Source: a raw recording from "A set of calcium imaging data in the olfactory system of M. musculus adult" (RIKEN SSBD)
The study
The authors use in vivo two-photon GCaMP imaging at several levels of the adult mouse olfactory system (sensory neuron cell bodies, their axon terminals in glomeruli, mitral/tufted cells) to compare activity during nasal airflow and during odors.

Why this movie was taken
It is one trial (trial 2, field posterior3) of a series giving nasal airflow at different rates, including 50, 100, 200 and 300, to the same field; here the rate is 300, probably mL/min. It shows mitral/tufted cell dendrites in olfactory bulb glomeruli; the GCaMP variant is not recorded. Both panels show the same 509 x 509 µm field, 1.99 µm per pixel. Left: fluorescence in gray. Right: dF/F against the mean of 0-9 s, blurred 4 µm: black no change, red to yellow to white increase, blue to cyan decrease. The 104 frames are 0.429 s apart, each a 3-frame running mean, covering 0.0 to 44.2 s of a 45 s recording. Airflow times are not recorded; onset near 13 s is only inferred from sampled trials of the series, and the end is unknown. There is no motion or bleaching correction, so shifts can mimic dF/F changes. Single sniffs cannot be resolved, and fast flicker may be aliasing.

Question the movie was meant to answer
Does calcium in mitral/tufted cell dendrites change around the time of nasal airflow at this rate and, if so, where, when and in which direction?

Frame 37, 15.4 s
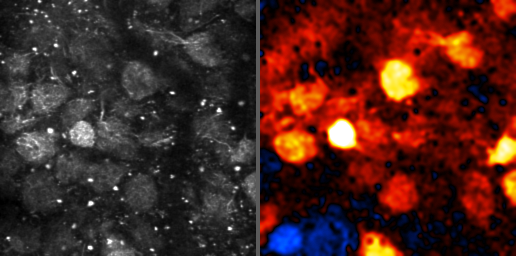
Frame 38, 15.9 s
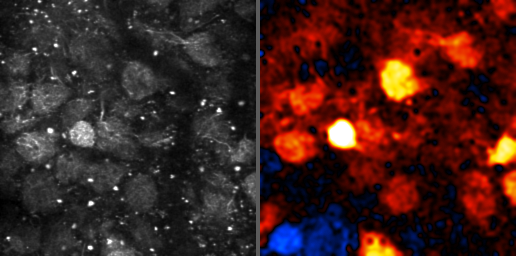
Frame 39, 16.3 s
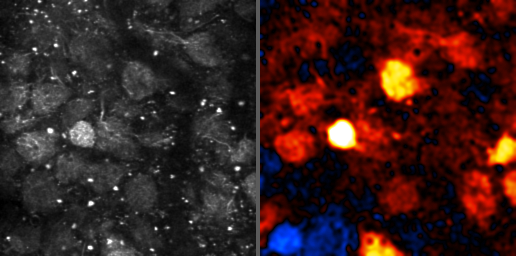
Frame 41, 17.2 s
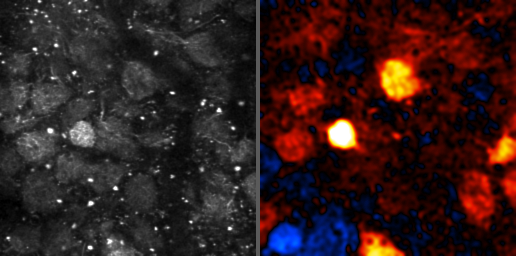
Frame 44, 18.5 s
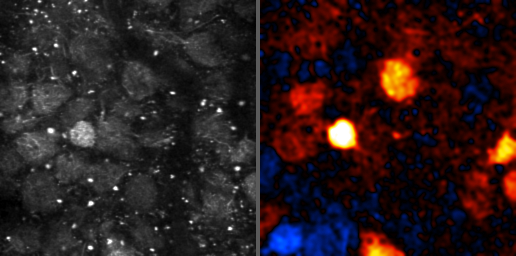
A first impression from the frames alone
An airflow-suppressed left-edge glomerulus switches to a long rise after the inferred end of airflow, seconds before the corner glomerulus rebounds. Seen: this left-edge area goes below its mean by about 15.0 s and stays low through 22-23.6 s. The same place is above its mean at 25.7 s and stays raised to about 34-35 s. The notes describe the dip and the rise separately and do not link them. The corner glomerulus also goes from suppressed to raised, but only by 28.8 s, while the patch beside the corner never rebounds. Inference: suppression may have at least two outcomes (rebound or lasting depression), and rebound delay may be specific to each glomerulus. That would argue against one common inhibitory signal being lifted at one moment. The glomerulus is cut by the field edge, so lateral tissue slip could contribute.

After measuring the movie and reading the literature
Air-suppressed glomerulus overshoots when nasal airflow apparently ends
In one imaged field of the mouse smell centre, a cluster of nerve endings is mildly quieted during an air stream through the nose and, when the air apparently stops, becomes more active than before for about ten seconds, while a more strongly silenced neighbour regains its resting level 3 to 5 seconds later and then overshoots too; this happened in all six recordings checked.

Mitral and tufted cells, the output neurons of the olfactory bulb, are active at rest, so their calcium can fall as well as rise. The reader reported a left-edge glomerulus that falls during nasal airflow and then rises above rest before a corner glomerulus does.

The limits come first. There is no stimulus or breathing trace, so the end of airflow, near 23.3 s, is inferred from sudden changes in other glomeruli. The cause of the rise was not tested. Everything comes from one field.

The observation holds in six of six movies: four at rate 300, one each at 200 and 50. The glomerulus falls 9-14%, then rises 26-28%, while baseline stretches of similar length drift by 3.4% at most. Fall and rise share the same pixels, and a one-pixel slip would matter by under 1%. Surrounding haze accounts for some of the rise, most at rate 50, but both phases survive its subtraction in all six. The edge crosses baseline 3.1-5.4 s before the corner in all six. The running mean over three frames cannot produce this.

Two details change. The edge rise is not late: it begins at 23.0-23.9 s, within a second of an OFF response elsewhere. And the patch beside the corner is briefly excited before its depression, which lasts in 4 of 4 movies at 300, but not in the single movies at 200 and 50.

Is inhibition lifted separately in the two glomeruli? The evidence is divided. If recovery is a simple exponential, separate start times fit better in all four 300 movies, but not clearly in the other two. If the corner recovers through slower steps, most of that advantage goes, except at 200, where the fit becomes implausible. The corner's fluctuations nearly vanish in its trough, as if firing had reached a floor that could hide an early recovery. I put the two readings at about equal odds.

Nor is the rise shown to be a rebound. A glomerulus unsuppressed at 300 has a larger OFF rise, and suppressed areas were no likelier to rise than unsuppressed ones in any movie. Independent OFF excitation or renewed breathing would fit; offset responses from sniff bursts are known in awake mice.

The probable source, Iwata et al. 2017, could not be read. The nearest paper opened describes odour-inhibited juxtaglomerular neurons that rebound variably when odour ends, and separate OFF cells. What remains new is airflow as the stimulus, output-cell dendrites, and a repeatable order of recovery in two glomeruli: a new case of a known kind. Varying airflow duration with a breathing trace would decide it.

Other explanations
1. In-plane motion or edge slip: excluded, at most 0.7% for 1 px. About 1%. Axial focus shift: unlikely but not directly measurable; puncta medians change -3.9 to +4.5% with no dip-then-rise pattern. About 3%.
2. Independent OFF excitation rather than rebound: open, about 45%. Glomerulus (65,165) gives +50 to +73% at 24.2-25 s with no suppression at 300. OFF rise over 8% is no commoner in suppressed than unsuppressed tiles in any of 6 movies: 2/18 v 15/76, 2/26 v 8/119, 3/18 v 23/104, 5/21 v 24/69, 4/30 v 18/125 and, at rate 50, 21/53 v 71/164; all p above 0.4. Tiles are not independent glomeruli, and decaying active glomeruli add to the counts, so this is weak evidence against rebound as a general rule.
3. Separately timed release in the two glomeruli: about 45%. Favoured by simple kinetics in the 300 movies; not separable from a floor or slow kinetics.
4. Return of natural breathing, ambient odour or a sniff burst: untestable here, about 25%, overlaps with 2.
5. Spontaneous fluctuation: rejected for the edge. Single baseline frames reach +9%, but 5 s means stay within -3.4 to +2.5% and the timing repeats.
6. Out-of-focus haze: contributes but does not explain. After subtraction dip and rise remain in 6/6.
7. Haemodynamic signal: about 3%, no second channel.

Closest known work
Nearest opened: PMC3578271 (passages): juxtaglomerular neurons in vivo. Inhibited cells resume firing rapidly when odour ends, 4 of 7 rebound above baseline, rebound varies among cells; separate OFF cells follow stimulus duration; of responding glomerular regions 11% were inhibited and 2% OFF. Same: suppression, rebound or OFF rise, heterogeneity. Left as new: nasal airflow as stimulus, M/T dendrites, and the repeatable order of recovery of two suppressed glomeruli in one field.
PMC3027679 (passages): rat M/T unit activity changes with nasal flow rate, including deodorised air; no glomerular rebound seen in the passages read.
PMC11908152 (passages): suppressed M/T glomeruli during odour, scaling with excitation; no rebound passage seen.
PMC8127944 (passages): M/T glomeruli in plumes; window extended 1 s because inhibition can induce rebound in tufted cells (citing Cavarretta 2018).
PMC6397952 (passages): M/T ON/OFF-like cells for odour concentration changes.
PMC3610170 (passages): apparent offset responses from sniff bursts, supporting rival 4.
PMC8059884 (passages): decreases in glutamate on inhalation; cites Balu and Strowbridge 2007 on mitral rebound discharges.
PMC13116878 (passages): says airflow-responsive mitral dendrites project to about 80% of glomeruli in Iwata 2017.

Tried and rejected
Edge slip: rejected. Dip and rise in different glomeruli: rejected. Spontaneous fluctuation: rejected. Edge rise delayed by seconds: rejected; it starts 0.1-0.9 s after (65,165) by threshold. 'Patch never rebounds' as a fixed outcome: holds in 4/4 at 300, not at 200 or 50. Rebound as a general consequence of suppression: not supported by tiles in 6/6 movies. A single common release time: not established; the simple model went against it in 4/6, and alternative kinetics gave mixed results. Processing: traces come from 8-bit display frames, gamma undone, display smoothing, no detector offset subtraction; percentages are approximate. The 3-frame running mean blurs onsets by about 0.4 s but cannot create a 10 s dip or rise, or the 3-5 s gap. Excerpting cannot either, as all 104 frames were used.

